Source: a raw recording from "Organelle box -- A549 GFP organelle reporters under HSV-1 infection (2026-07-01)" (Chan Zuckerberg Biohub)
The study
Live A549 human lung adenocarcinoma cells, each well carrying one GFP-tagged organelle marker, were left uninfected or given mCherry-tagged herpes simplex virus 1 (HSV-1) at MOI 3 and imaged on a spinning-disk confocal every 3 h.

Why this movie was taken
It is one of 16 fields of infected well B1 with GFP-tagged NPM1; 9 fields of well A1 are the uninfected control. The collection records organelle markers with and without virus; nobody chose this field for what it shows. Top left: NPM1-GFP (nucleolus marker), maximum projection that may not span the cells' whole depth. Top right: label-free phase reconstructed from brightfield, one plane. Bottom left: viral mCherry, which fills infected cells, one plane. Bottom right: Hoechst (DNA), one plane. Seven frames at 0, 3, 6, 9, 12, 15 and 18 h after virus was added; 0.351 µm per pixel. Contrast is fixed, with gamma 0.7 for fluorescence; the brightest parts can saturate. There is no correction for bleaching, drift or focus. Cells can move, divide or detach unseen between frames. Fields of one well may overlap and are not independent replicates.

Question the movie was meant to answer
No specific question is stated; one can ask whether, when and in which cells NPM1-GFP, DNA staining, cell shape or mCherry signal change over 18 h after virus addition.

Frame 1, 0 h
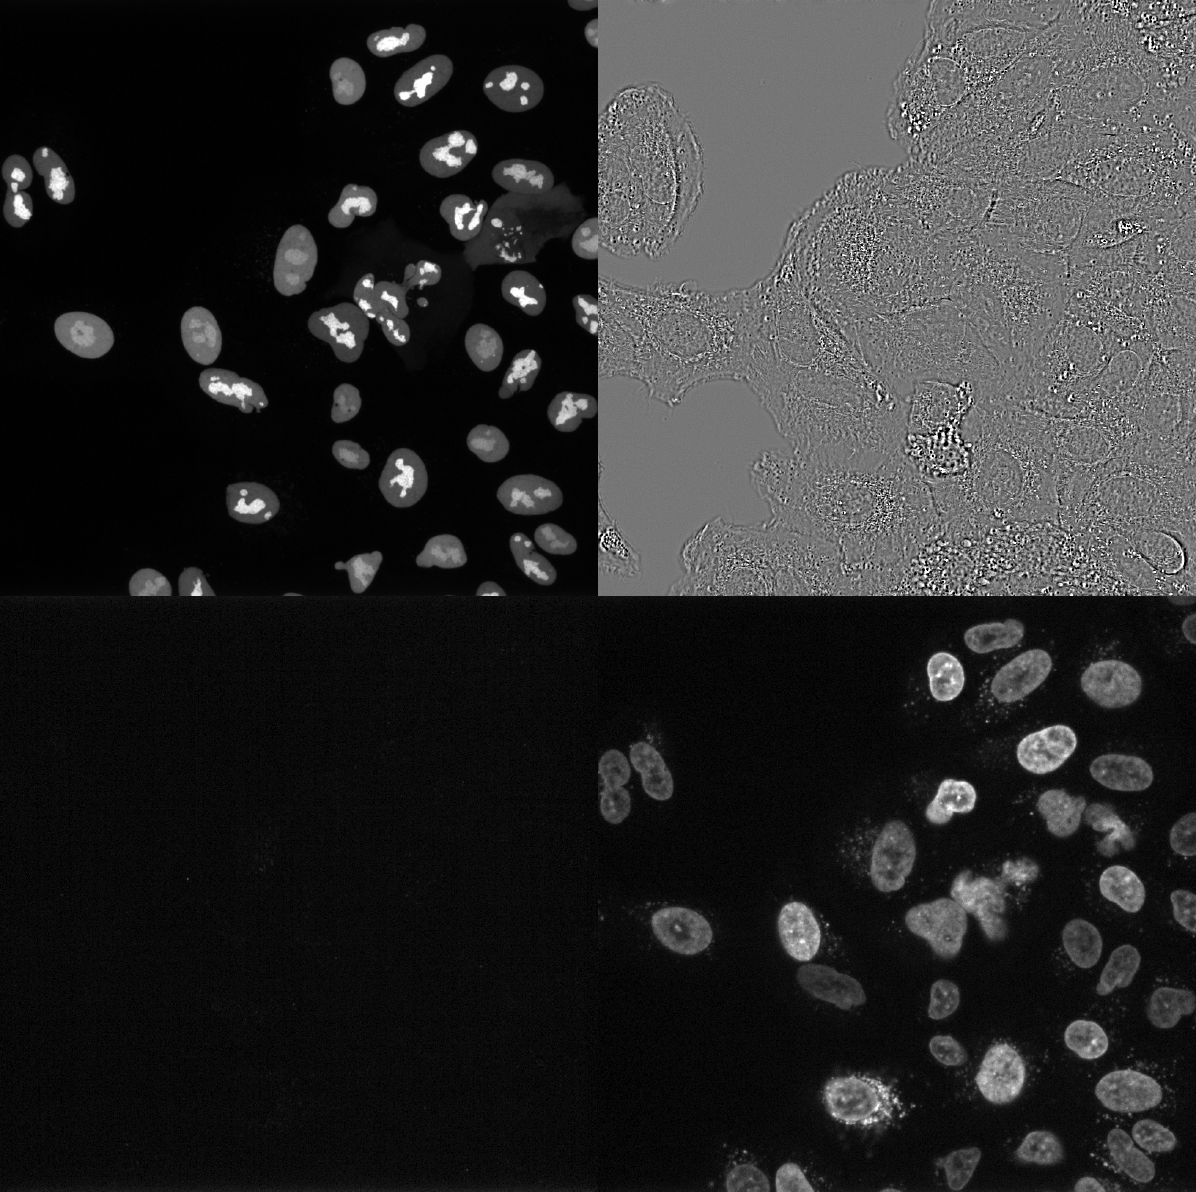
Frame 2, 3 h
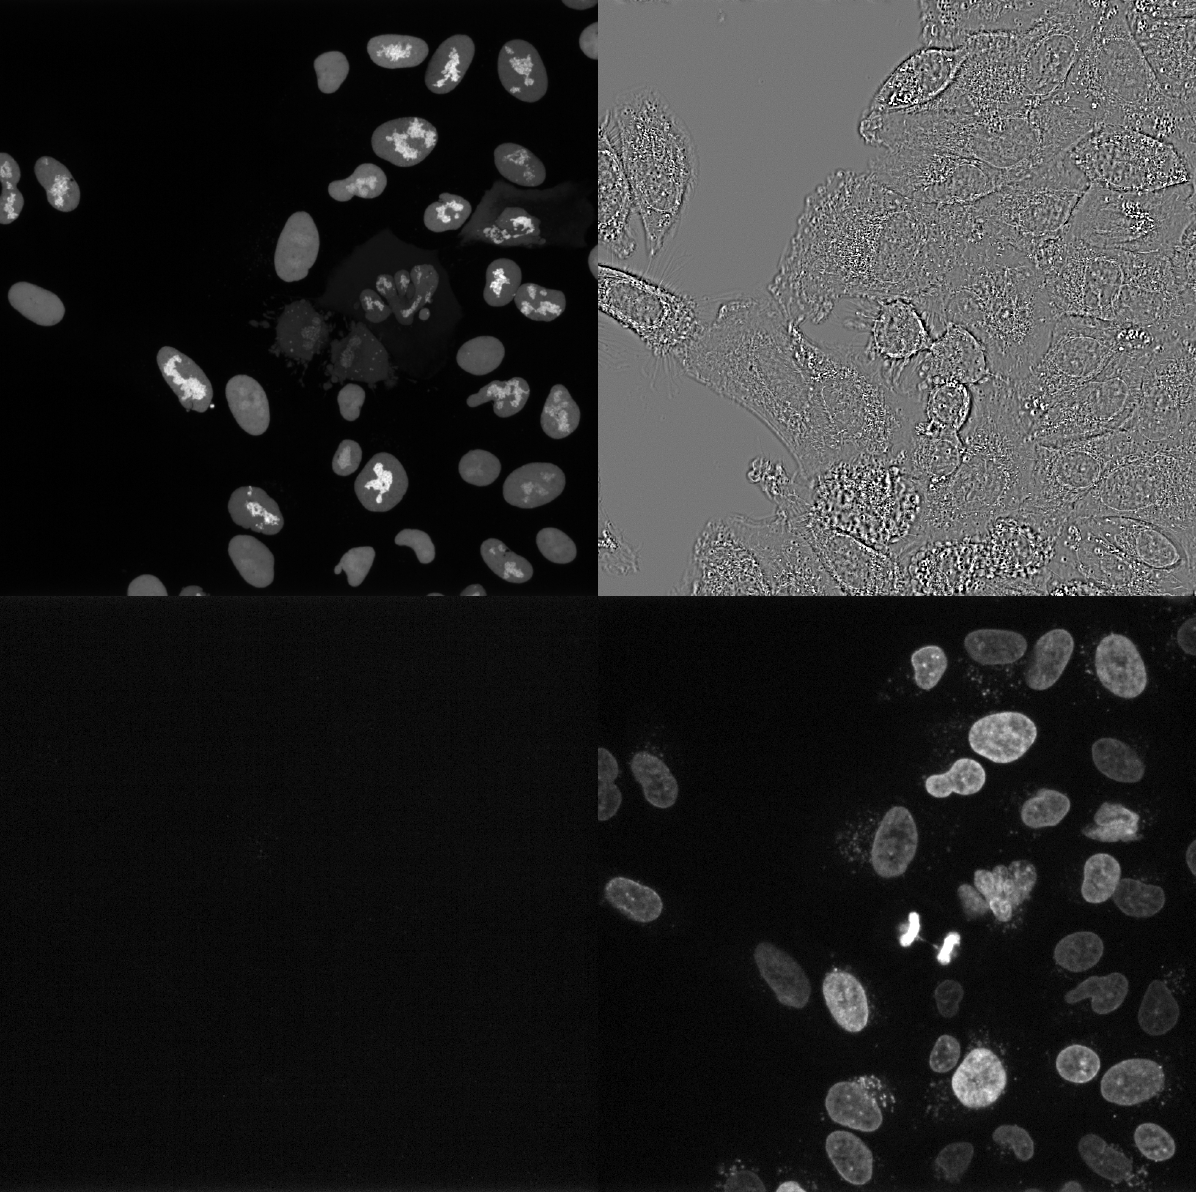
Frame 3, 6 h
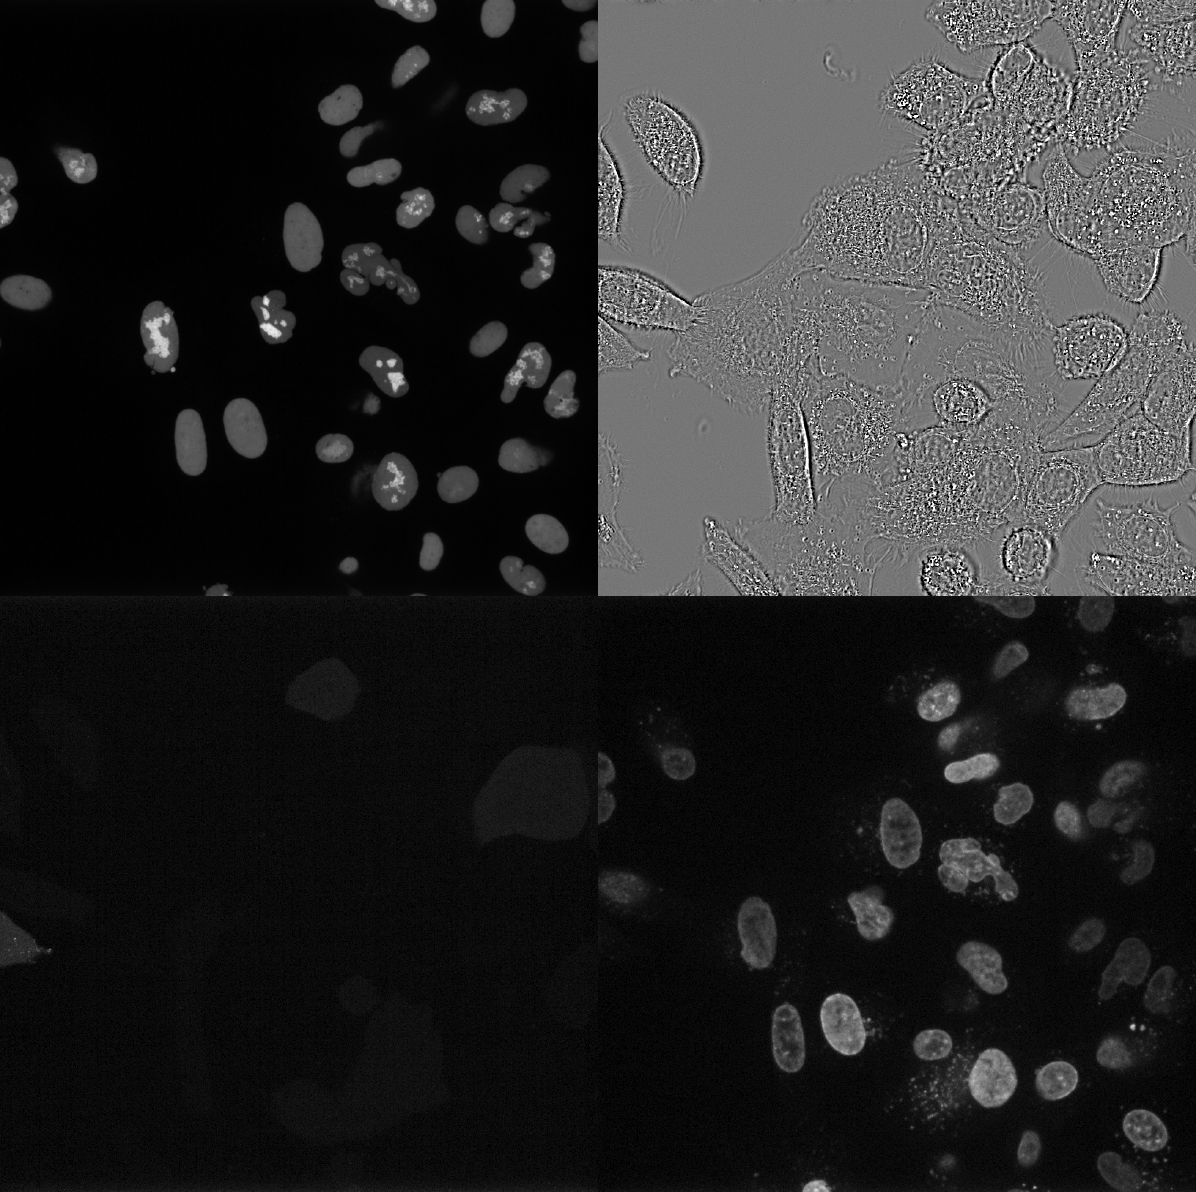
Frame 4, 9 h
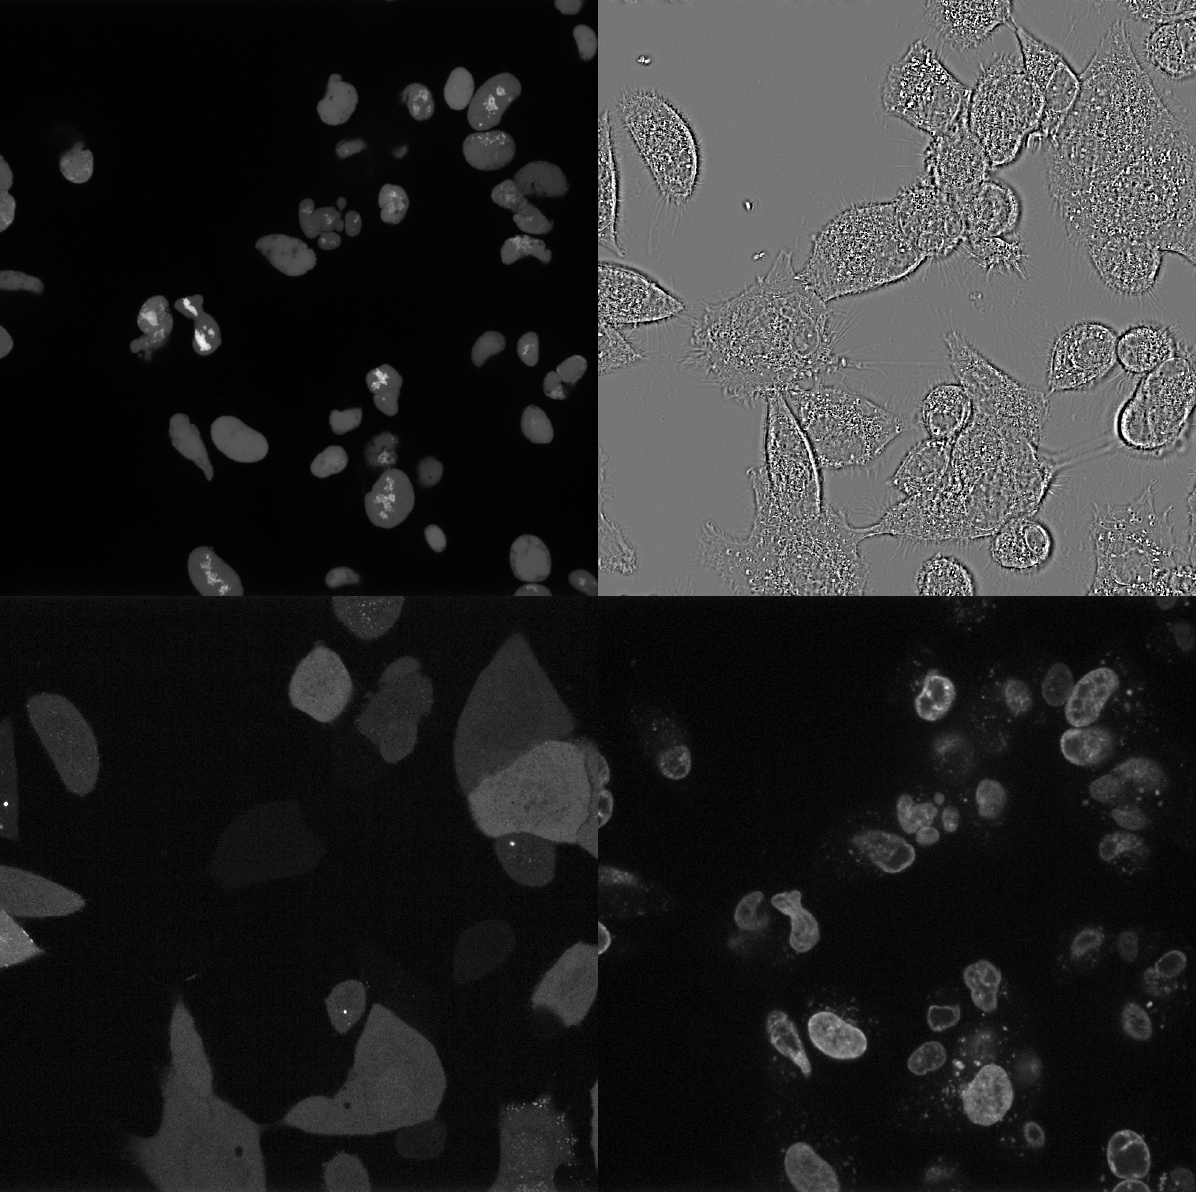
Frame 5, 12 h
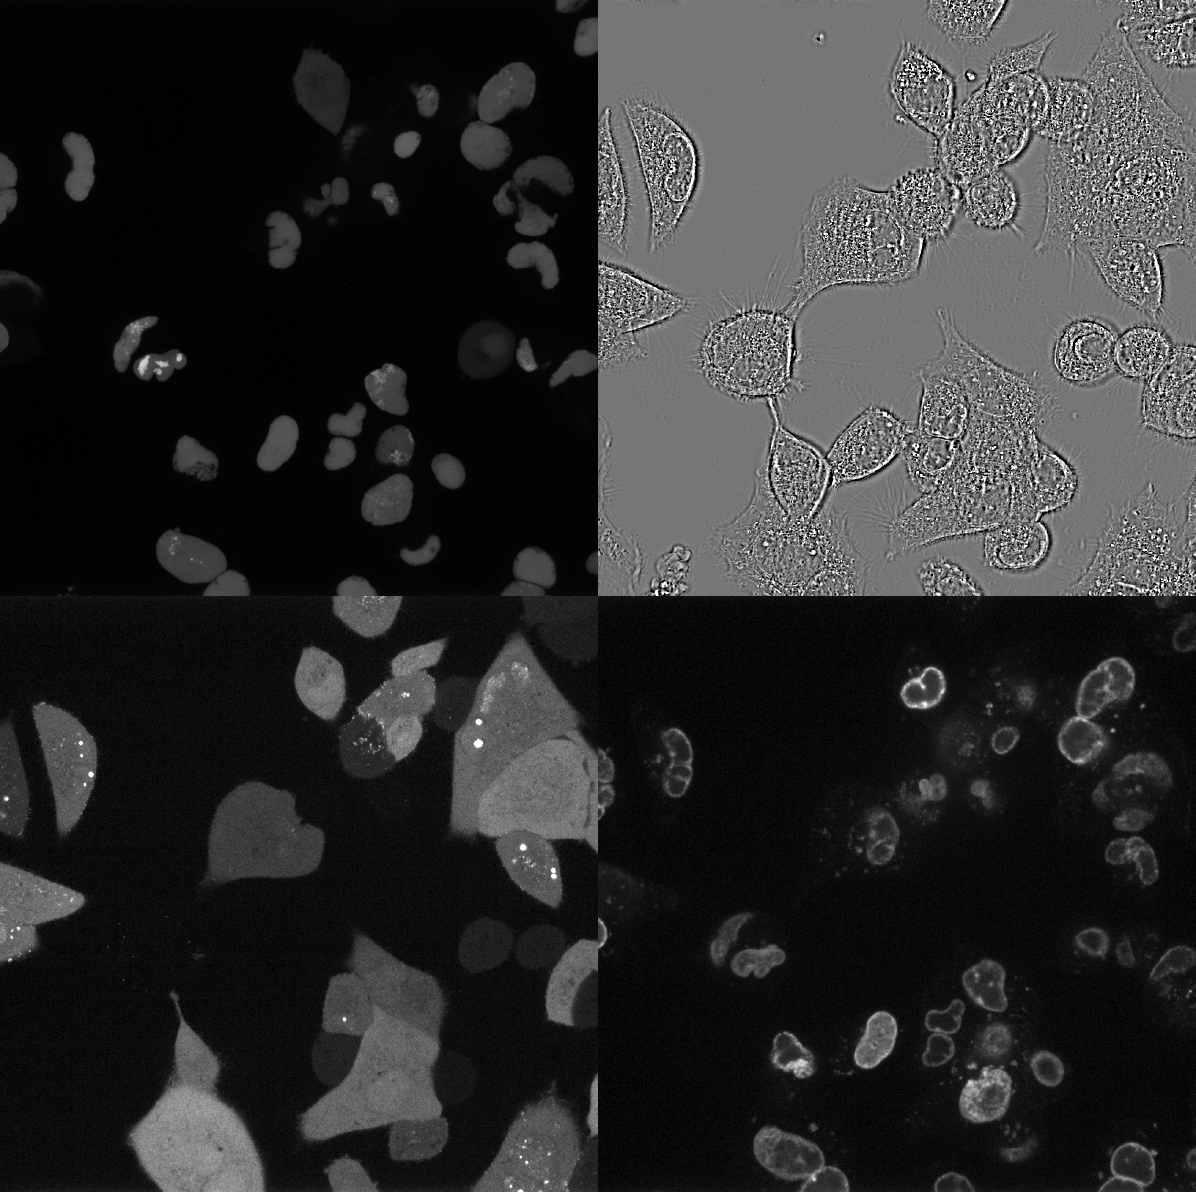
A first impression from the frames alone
NPM1 leaves nucleoli by 3 h, before detectable reporter, and seems to go furthest in the dimmest cells. Seen: between 0 and 3 h many dim nuclei become nearly even, while brighter ones keep ragged NPM1-rich bodies. No mCherry is detectable until about ten cells at 6 h. Two uninfected fields keep their contrast. Established: NPM1 assembles in the granular component by multivalent, concentration-dependent interactions, and UL24, a known viral cause of NPM1 redistribution, is not an immediate-early protein. Inference: an incoming tegument protein or immediate-early product may weaken NPM1's nucleolar interactions. Cells with little NPM1-GFP would then cross the dissolution threshold first. The reporter's delay and maturation may exaggerate the apparent lead.

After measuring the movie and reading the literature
Herpes loosens a nucleolar protein within three hours
In 73 of 77 followed cells of one herpes-infected well, the protein NPM1 had partly left the nucleolus by three hours, before the virus's red reporter showed; cells with faint nucleoli ended nearly even, but how much NPM1-GFP a cell had did not predict its loss.

NPM1 is a major protein of the nucleolus's granular component. In one HSV-1-infected well, NPM1-GFP contrast fell by more than 15% within 3 h in 73 of 77 followed nuclei, against 3 of 29 in uninfected fields. Median contrast in this field went from 4.7 to 2.4 at 3 h and 1.2 at 18 h; three other fields of the well repeat the early fall and two control fields stay level. No nucleus shows reporter at 3 h, yet 28 of 111 are nearly even. A viral cause is likely but untested: there is no mock or inactivated inoculum and no second infected well.

Maximum projection is unlikely to create the fall. Controls are projected alike, loss is unrelated to change in nuclear area, and 55 of 58 nuclei that did not shrink still fell. The projection does prevent balancing total GFP between compartments.

Dim nuclei do end more even: 19 of 24 against 0 of 53 bright ones. They are not the low end of a continuum. Starting contrast has two peaks, the dim class is also present in controls at every time, and its nucleoplasm is brighter. Mean GFP does not predict loss within a class or after starting contrast is included, so the proposed link to low NPM1-GFP lacks support, though a modest effect remains possible.

Whether the dim class is itself more sensitive is undecided. For a shared proportional loss: remaining contrast is 0.70 in dim and 0.63 in bright cells; log contrast shows no class effect (0.03±0.09); bright-cell losses predict dim-cell contrast of 1.20 (1.15-1.30), observed 1.30. Against it: by coefficient of variation dim nuclei lose more (-0.35±0.14), and constant fractional loss of excess contrast predicts 1.51. I hold the proportional reading at about 60%. The dim class's origin is unknown; apparent clustering disappears when close neighbours are ignored.

The remaining interest is timing. Dispersal of B23/NPM1 by HSV-1, involving UL24, is known. The nearest opened paper says B23 is not markedly affected until after 8-14 h. What is left as new is partial loss by 3 h in live A549 cells. The bodies left at 3 h might still look like nucleoli in a stain, so this may refine rather than contradict it. Immediate-early ICP22 inhibits CDK9 (abstract) and flavopiridol disperses nucleolin within 2-3 h, making this one candidate; early UL24, a virion protein, inoculum effects and tag behaviour remain. Nuclei with lower contrast later carry more reporter (rho about -0.3), a correlation only.

Needed: mock and inactivated inoculum, UL24- and ICP22-null virus, endogenous NPM1 staining at 1-4 h, and cloned reporter cells.

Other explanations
1. Low NPM1-GFP cells cross a dissolution threshold first (first reader). Against: no GFP effect within class or after starting contrast. Total NPM1, tagged plus untagged, is unmeasured. About 10%.
2. The dim class is a distinct population that virus affects more. For: two peaks, presence in controls, and the CV result. Against: no class effect in log K. Clustering of like neighbours (121 of 175 vs 101 expected) disappears when neighbours nearer than 60 pixels are ignored (106 vs 101, p=0.23), so split lobes of one nucleus or close sisters could make it; no evidence of heredity. About 30%.
3. Dim cells are infected faster. Not tested: 0 h class was not followed to reporter onset. About 10%.
4. Inoculum, handling or well effect. Against: it progresses to 18 h alongside reporter. Not excluded. About 15%.
5. Agent of the early loss: early UL24, ICP22 blocking CDK9, or a virion protein. Not separable here.
6. Bleaching, focus, saturation, nuclear rounding: against each, see the artefact checks.

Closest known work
NEAREST, opened at passages: PMC2885023. Endogenous B23/NPM1 still outlines nucleoli at 7 h, and the authors say it is not markedly affected until after 8-14 h, agreeing with Calle et al. 2008 (cited there, not opened). Left as new here: partial loss of live NPM1-GFP contrast by 3 h in A549 (73 of 77). Not a direct conflict: different cells, dose and stain versus tag, and the ragged bodies left could pass for nucleoli in a stain.
PMC3019417 (opened): HSV-1 redistributes B23; UL24 is involved during infection and is sufficient alone. No times given.
PMC10535440 (opened at passages): UL24 localisation at 9 and 18 h; restates B23 dispersal.
PMC9412354 (opened at passages): KSHV; calls UL24 a late protein behind HSV-1 NPM1 dispersal.
PMC10723795 (opened at passages): CDK9 inhibitors; flavopiridol disperses nucleolin-GFP within 2-3 h.
PMC4169428 (abstract only): ICP22 inhibits CDK9.
PMC4786410, PMC5827731 (abstracts only): NPM1 phase separation.

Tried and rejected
Automatic linking alone made some wrong pairs in crowded areas, so infected pairs were checked on thumbnails and 18 dropped; control links were not hand-checked, and their fold range (0.81-1.81) includes likely mislinks. Total GFP balance was rejected because a maximum projection over-weights compact bodies. Hoechst mean and texture do not separate the classes (p=0.92, 0.10); nuclear area (p=0.03) and integrated Hoechst (294 vs 405 thousand, untested, one plane) are lower in dim cells, so a cell-cycle contribution is not excluded. An earlier statement that nuclei lost a third or more was too wide: 37 of 77 did. Dropping single fields leaves class coefficients of -0.09 to -0.39, all within two standard errors of zero. Timing of NPM1 loss and mCherry is loose in individual cells: one of the slowest nuclei appears to lie in a cell already faintly red at 6 h (a check picture; cells may overlap). The undocumented folder other8 appears in a check but was not used. The last search was refused by the limit.

